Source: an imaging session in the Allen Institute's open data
# Two timescales of inhibitory activity in the visual cortex of a mouse that ignored its task

This mouse was supposed to lick whenever a picture changed. It answered 6 of 337 changes. It spent the hour alternating between bouts of running and rests of up to several minutes, while the pictures kept flashing. That makes the session a poor record of decisions and a good record of how cortical inhibition reorganises when an animal changes state.

Most inhibitory neurons in its primary visual cortex switched on and off with the wheel, within a second or two. About one in seven did the reverse, and did it slowly. These cells faded over tens of seconds of running and crept back over tens of seconds of rest. Yet a brief twitch of the wheel excited them. Movement seems to reach them by two routes, a fast one that excites and a slow one that suppresses.

A second division cut across the first. Nearly half of the cells became more active when an expected picture failed to appear, and as a group they stayed active for five minutes when the pictures stopped altogether. Their apparent surprise looks largely like release from suppression.

## The circuit and the experiment

Inhibitory neurons of the upper cortex fall into a few families, known from other work. Parvalbumin (PV) cells inhibit the cell bodies of excitatory neurons. Somatostatin (SST) cells inhibit their dendrites. VIP cells mainly inhibit SST cells, which inhibit them in return. Neurogliaform cells and their relatives supply slow inhibition in and near layer 1.

In this female mouse, almost five months old, inhibitory neurons of all families were targeted with the calcium indicator jGCaMP8s. The recording does not say which cell belongs to which family, so every family name attached to a group below is a guess. Eight planes, each 400 µm wide and lying 28 to 310 µm deep, were imaged about 11 times a second. They held 475 usable cells, after discounting 43 very noisy ones and 52 probable second views of a cell in a neighbouring plane.

For an hour, one of eight natural images flashed for 250 ms every 750 ms. The image repeated several times and then changed, and licking after a change earned water. On 204 occasions a flash was omitted. Five minutes of blank screen came before and after the task, followed by ten repeats of a 30-second film. The images were the protocol's second set, which at this stage a mouse has normally met before, but only recently.

Activity is given as fluorescence above baseline (ΔF/F, in percent), and differences in percentage points. Bands in the figures show standard errors across events. Responses began about 50 ms after image onset, as expected with correctly aligned clocks. No pupil measurements were available, so the wheel is the only gauge of arousal.

## One cell in seven prefers rest

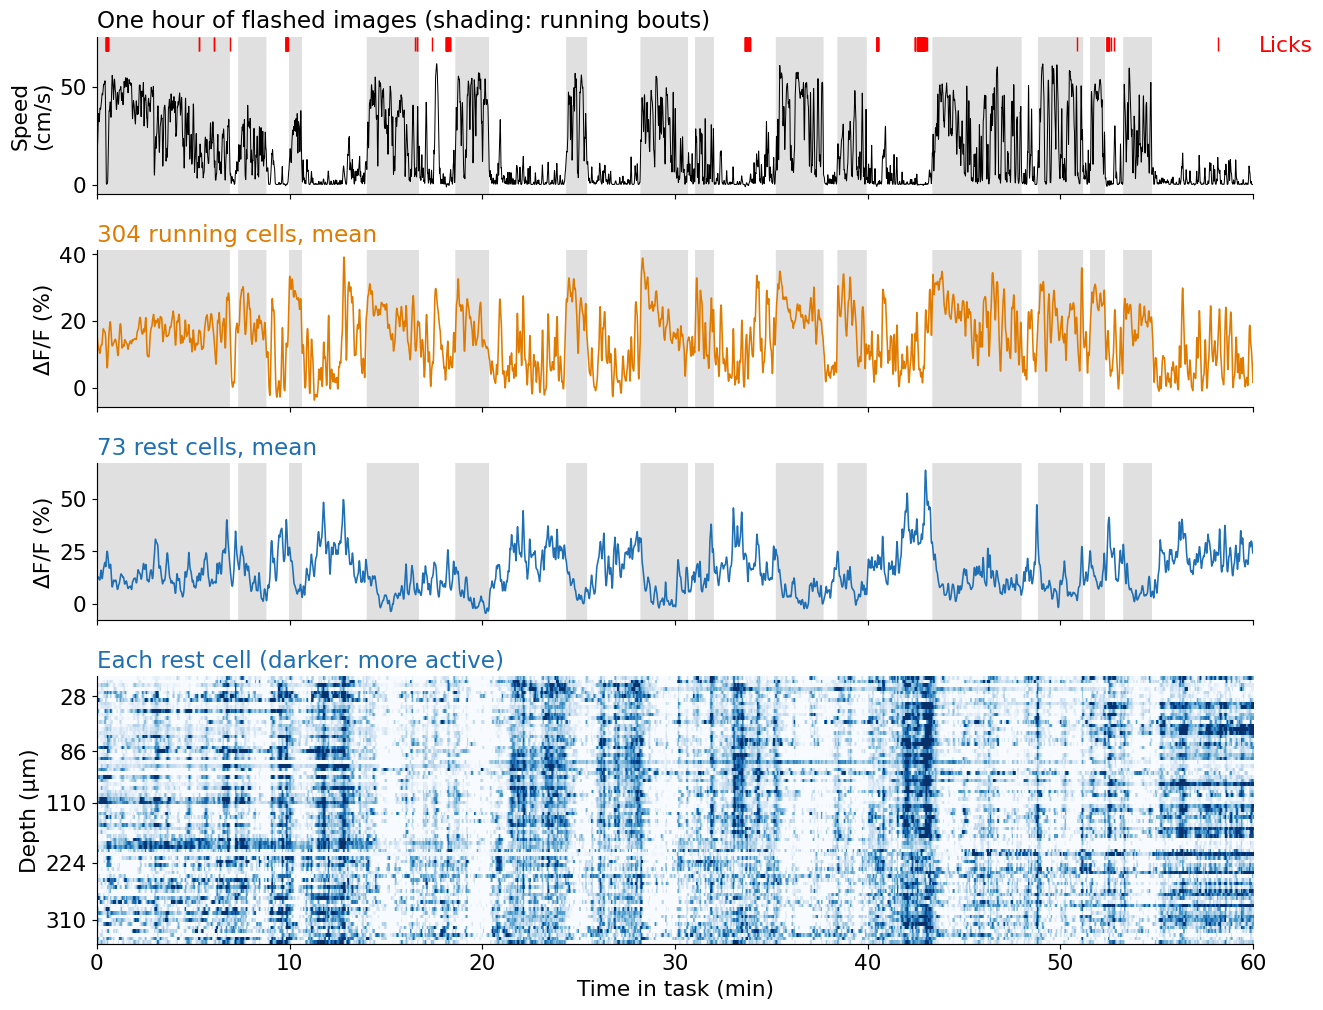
Running bouts, averaging 28 cm/s, filled 52% of the task. They raised the activity of 304 cells (64%), on average from 10% to 20%. I call these running cells. Another 73 cells (15%), the rest cells, fell from 21% during rests to 10% during bouts. Sliding the running record out of register with the activity yielded only 12 such cells on average, and matched the real count in 1 to 2% of attempts. The preference was stable: of 55 cells that preferred rest in the first half hour, 51 leaned the same way in the second. Rest cells form the tail of a continuum and are not a sharply separate class.

Running can move the brain and change its blood volume, and both alter fluorescence. Neither explains these cells well. The neuropil, the mesh of fibres around each cell, brightened during running around all 73, while the uncorrected signal of 65 of the cells dimmed. Half had a running cell as their nearest neighbour, typically under 30 µm away. The focus drifted during the session, fading some cells and brightening others. A vertical shift during running would dim mainly one of those sets, yet 32 rest cells came from the first and 31 from the second.

The preference did not need images. On the final blank screen, 67 of the 73 cells still varied inversely with speed. During the film, when the mouse ran in short spurts, half or fewer did so. Yet allowing for current movement, about nine in ten were still less active the more the mouse had recently run. The spurts probably masked the preference, though five minutes is too short to be sure.

Other work offers candidates. Certain PV basket cells, one kind of SST cell, one neurogliaform subtype and a VIP type thought to lie in layer 1 are most active in quiet states. Subtypes that prefer quiet tend to express more inhibitory receptors for acetylcholine (Bugeon and colleagues, 2022, PMC9279161). The rest cells here could be a mixture of these.

## Rest cells lag behaviour by tens of seconds

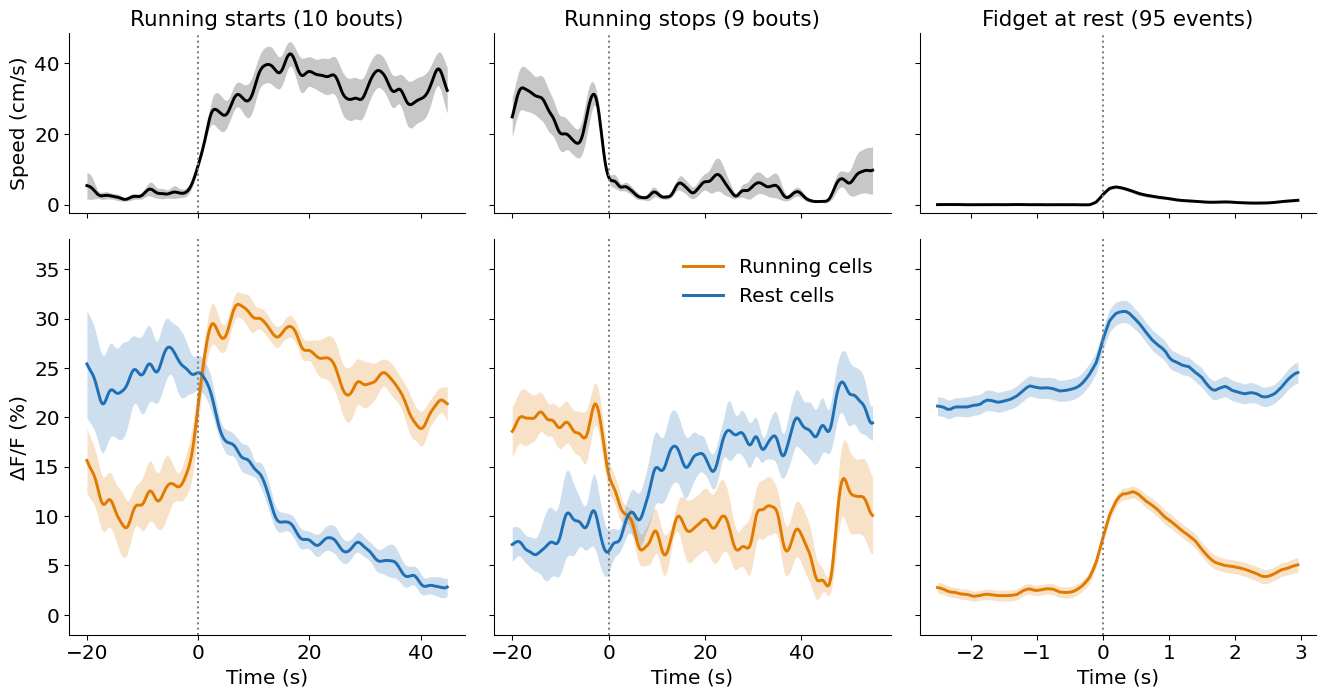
The two groups were not mirror images. When a bout began, running cells rose with the wheel, from 12% to 28% over the first five seconds. Rest cells had barely moved by then, from 24% to 22%. They sank to 4% only after 30 to 45 seconds, with a time constant of about 16 seconds (95% interval 11 to 38). They declined in all ten bouts that followed a long rest.

When the mouse stopped, running cells dropped with a time constant of one to two seconds. Rest cells stayed at 8% for the first five seconds and reached about 20% after 30 to 55 seconds, climbing in eight of nine long rests. Both groups were therefore active at the start of a run, and both were quiet just after its end.

The recovery was not caused by leftover movement. At moments when the wheel was motionless, rest cells stood at 13% within 15 seconds of a bout and at 23% more than 45 seconds after one. Running cells stood at 2% and 3%. The early figure draws on only half a minute of stillness in total, and the difference in rest cells could lie anywhere from 4 to 15 points. Still, two equally motionless moments can hold different patterns of inhibition, depending on what the animal did a minute earlier.

The decline during running was less exclusive. Running cells also sagged, from 30% in the first ten seconds of a bout to 20% beyond 45 seconds, although the mouse was running slightly faster by then. Some of that decline may be adaptation shared by the whole network, or a blood-flow effect. The slow climb after stopping is what sets rest cells apart.

The indicator is far too fast to create these delays, since the same cells followed individual image changes. A neuromodulator is a more probable cause. Cholinergic axons in cortex are known to stay active throughout walking and to quieten slowly afterwards, along with the pupil (Reimer and colleagues, 2016, PMC5105162). My guess is that acetylcholine, acting on inhibitory receptors, gradually turns the rest cells down and gradually lets them go.

## A fidget excites the cells that a run suppresses

Rests were punctuated by small movements. There were 95 isolated fidgets, each shorter than two seconds and typically peaking at 8 cm/s. If movement simply inhibited rest cells, a fidget should have produced a dip. Instead they rose by 7 points, close to the 9 points of running cells, and peaked within about half a second.

Fidgets reliably excited 56 of the 73 rest cells and suppressed one. Across the whole population they excited 416 cells and suppressed 7. Some of this is shared glow from the neuropil. With the neuropil subtracted in full, a deliberately harsh correction, 34 rest cells remained excited and 6 were suppressed. Cells drifting into focus and out of focus responded equally, which argues against a mechanical jolt.

Whether such a cell counts as excited or suppressed by movement thus depends on how long the movement lasts. A fast arousal or motor signal probably reaches nearly all inhibitory cells, while only sustained running builds up the slower suppression. This would also explain why rest cells hold their level for the first seconds of a run, when the two influences would cancel.

## Omission responses look like release from suppression

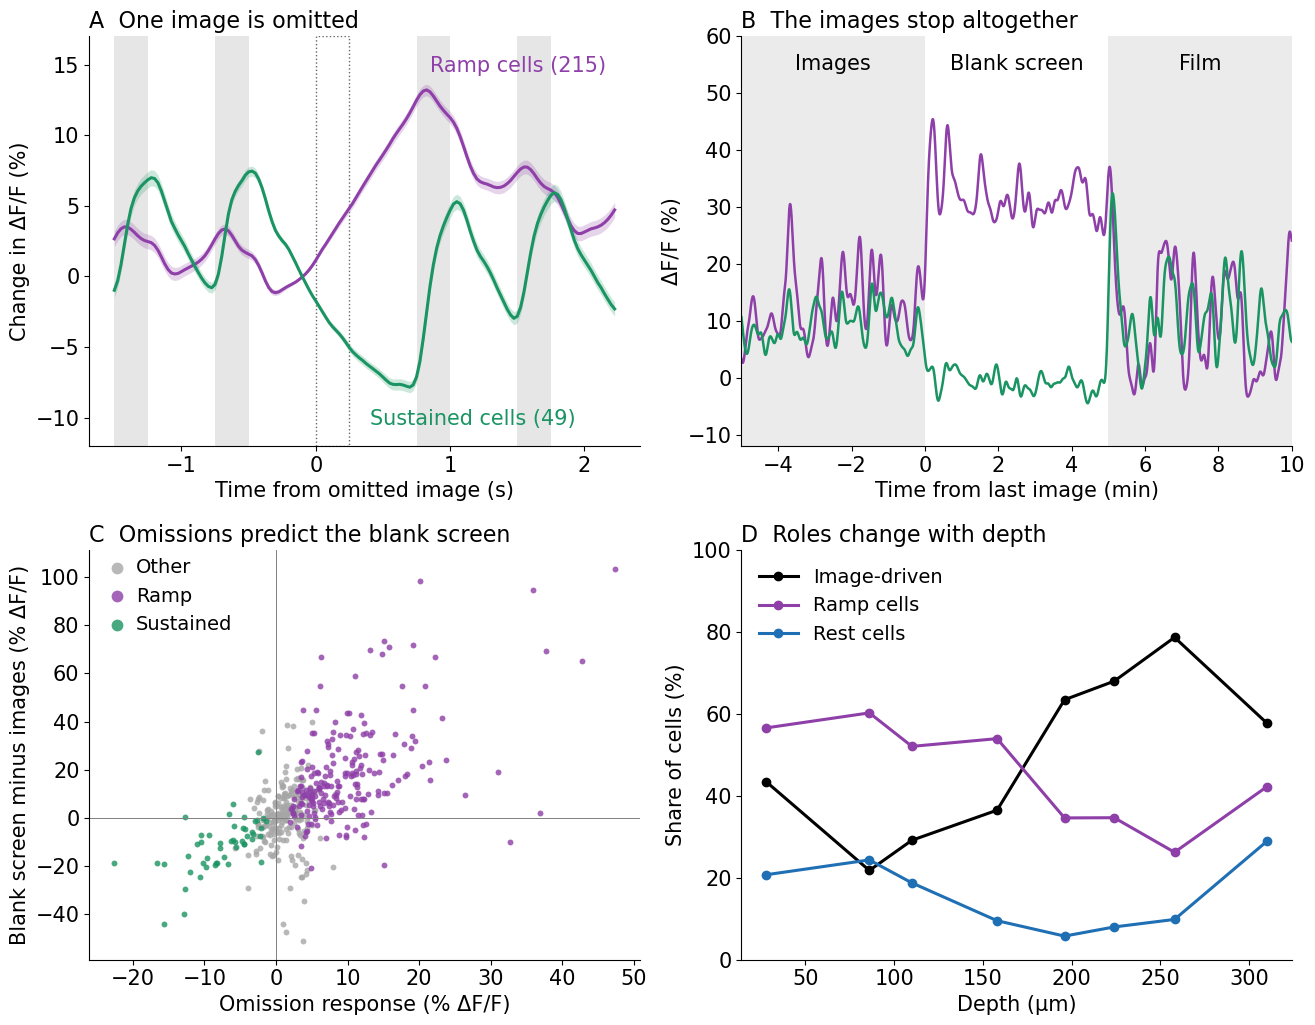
When a flash was omitted, 215 cells (45%) climbed steadily until the next image arrived (panel A, where grey bars mark images). These ramp cells gained 10 points on average, and the strongest gained 47. As a group they rose on 95% of omissions, and by similar amounts whether the mouse ran or stood still. Only 5 of them showed a clear dependence on which image was missing. Ramp cells are defined independently of running preference: 153 were running cells and 22 were rest cells.

Another 49 cells (10%) did the opposite. These sustained cells were driven by images, stayed up through much of the gap between flashes, and sank by 8 points when a flash was missed.

Two observations suggest that the ramp is not mainly an error signal. First, it began about 300 ms before the image was due, when nothing unexpected had yet happened. It began the same way in ordinary gaps, where the next flash cut it short.

Second, it became a plateau when the images ended (panel B). Ramp cells went from 14% late in the task to 32% on the blank screen. They were still at 31% in its last two minutes, long after any flash could have been expected. The film, after a brief initial burst, brought them down to 10%. Sustained cells went from 11% to about zero and back to 11%. The mouse resumed running half a minute into the blank, but the ramp cells' rise held both during running (22% to 33%) and in the few still moments (8% to 31%).

Across all cells, the response to a single omission predicted the response to five blank minutes, with a rank correlation of 0.63 (panel C). It also predicted which cells fell when the day's first images appeared (−0.51), before any rhythm had been set up in that session. One detail leaves room for expectation: the ramp steepened from about 7 to 15 points per second around the time the image was due. The fading tail of the previous response could also produce that bend.

In other mice, VIP cells ramp between familiar images and through omissions, whereas novel images drive them (Garrett and colleagues, 2020, PMC7043888). Electrical recordings likewise find that firing in visual cortex ramps through omissions without interruption (Science Advances, 2025, PMC12094227). The ramps here resemble the familiar-image pattern, and they needed no engagement in the task.

The natural guess is that many ramp cells are VIP cells, held down by image-driven SST cells, which would be the sustained group. The averages fit, but single trials give no support. Omissions on which sustained cells fell further did not bring reliably larger ramps (correlations between about −0.2 and 0.2, depending on state and neuropil correction). Both groups could instead be following a third party, such as the local excitatory cells.

## Blank screens favour shallow cells, images favour deep ones

During at least one image, 235 cells (49%) rose reliably even after full neuropil subtraction. The ordinary correction gave 75%. These image-driven cells made up 30% of the population at 28 to 110 µm and 69% at 224 to 310 µm. About a quarter were ramp cells, already climbing when the flash arrived, but the gradient held without them (23% and 50%). Ramp cells ran the other way, from 57% to 34% (panel D). This fits the known concentration of VIP cells in the upper layers and of PV and SST cells deeper down. But ramps were just as common in layer 1, where VIP cells are a minority, so other families probably ramp too.

Rest cells had two homes. They formed 22% of the top three planes, 8% of the middle four, and 29% of the deepest. The deepest plane was scanned together with the shallowest, but its rest cells were not ghosts of those above: none lay within 30 µm of the position of a shallow rest cell. Rest cells down to 158 µm took about 25 seconds to recover halfway after a run, and deeper ones about 7 seconds. With only nine stops, this is just a hint that two cell types share the preference.

Only 23 cells (5%) dipped reliably during the flash of some image, but most suppression showed later. In the quarter second after the flash, about a third of all cells fell below their starting level, and three quarters of those were ramp cells. Few cells ignored the screen entirely. Depending on the strictness of the criterion, 70 to 90% followed the film, and only 4 to 9% had no firm response to anything shown. Most of those tracked running or rest. Truly silent neurons would probably have escaped detection.

## Running lowers the rest cells' response to a gap, but not to a change

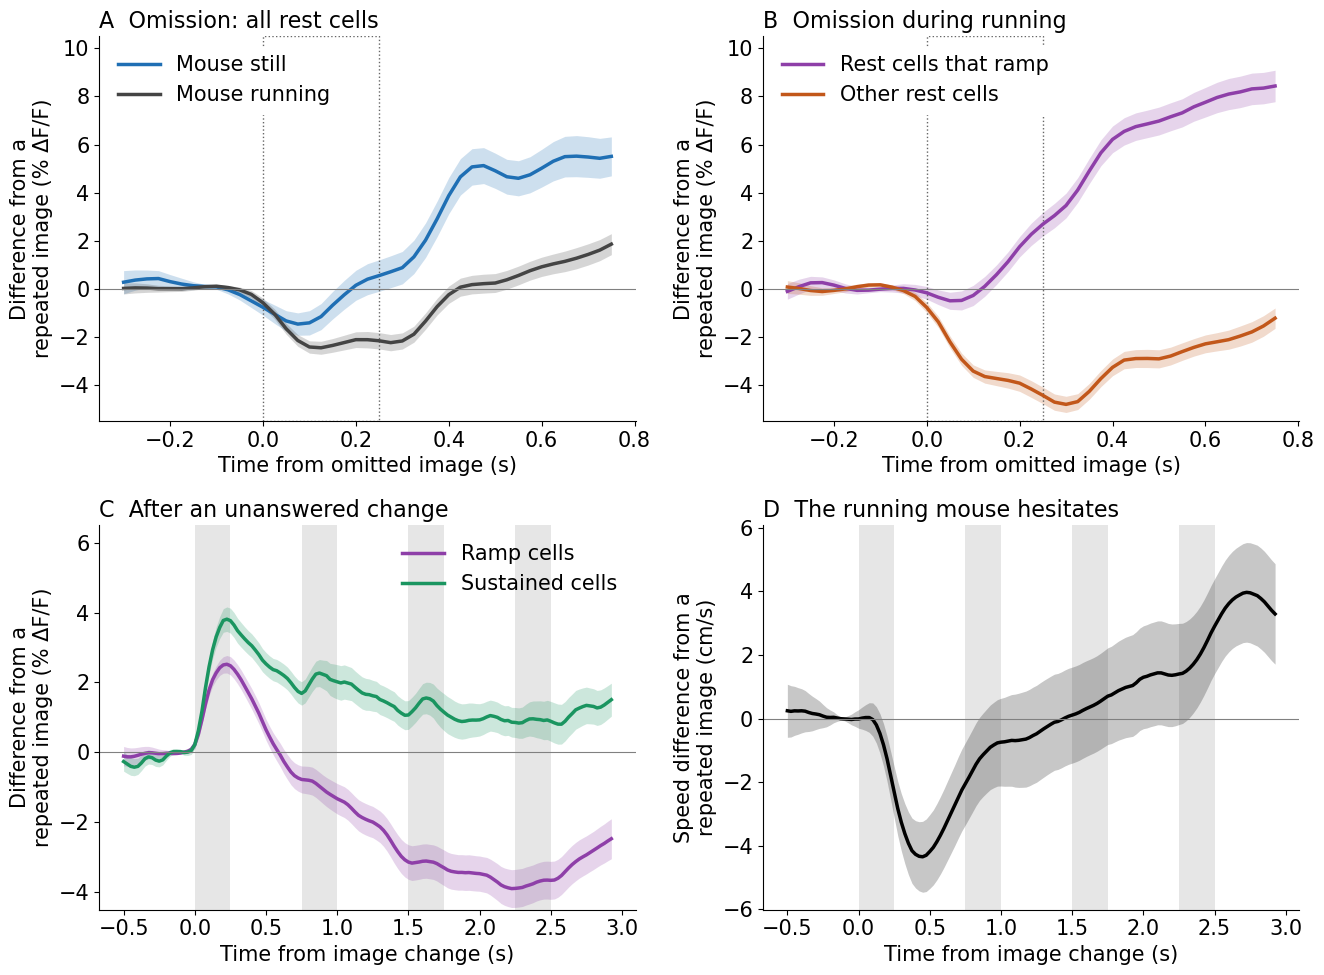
On average, rest cells responded to omissions mainly when the mouse was still (panel A). Compared with an ordinary flash in the same state, an omission raised them by 5.3 ± 0.8 points during stillness (61 omissions) and by 1.0 ± 0.4 during running (87 omissions). The difference survived full neuropil subtraction. Nor was it a startle movement, because the response was at least as large when the wheel stayed motionless throughout.

The small average during running hides two opposite responses (panel B). The 22 rest cells that were also ramp cells still gained 8 points, against 10 during stillness. The others went from a gain of 3 points to a loss of 2. The shift was not peculiar to rest cells: sustained cells lost 5 points during stillness and 9 during running. The remaining ramp cells gained about 10 points in either state.

A change of image added about 3 to 4 points to rest cells in both states, so running had not silenced them. One guess is that during running more of their activity depends on the images, so that a missing flash withdraws excitation as well as suppression.

## Unanswered changes still reach the cortex and the legs

The mouse's failure to lick was not a failure to see. A new image evoked about twice the population response of a repeated one, 5.1 points against 2.3, and the excess was gone by the second flash. On held-out trials, the population identified which of the eight images had appeared on 87% of changes and 63% of repeats, against a chance level of 12.5%. It distinguished 316 changes with no nearby lick or reward from repeats with a score of 0.93, where 0.5 is chance and 1 is perfect. Recovery from adaptation in the excitatory inputs is the simplest explanation.

Each change also left a longer wake (panel C). After a brief rise, ramp cells fell 3.0 ± 0.5 points below their usual course one to two seconds later, whether the mouse was running or still. Sustained cells stayed about 1 point above theirs, an effect seen only during running. A fresh image thus pushes the two groups in the opposite direction from a missing one, as expected if ramp cells report how weak recent visual drive has been.

The legs reacted too (panel D). From about 33 cm/s, the running mouse slowed by 3.8 cm/s more after an unanswered change than after a repeat, within half a second. It slowed after omissions as well. The size of the hesitation after a change was unrelated to the size of the inhibitory response on that trial, so these cells need not be its cause. The change evidently reached the motor system, and what was missing was probably the motivation to lick.

## How far this goes

This is one session in one mouse, and the slow timings come from about ten transitions in each direction. The focus drifted by 8 to 15 µm, enough to fade or brighten more than half of the cells by at least a quarter, so nothing can be said about learning across the hour. The proposed roles of acetylcholine and of SST and VIP cells remain untested. What the session does show is that the make-up of inhibition in this patch of cortex depended both on recent visual input and on how long the animal had been running or resting.

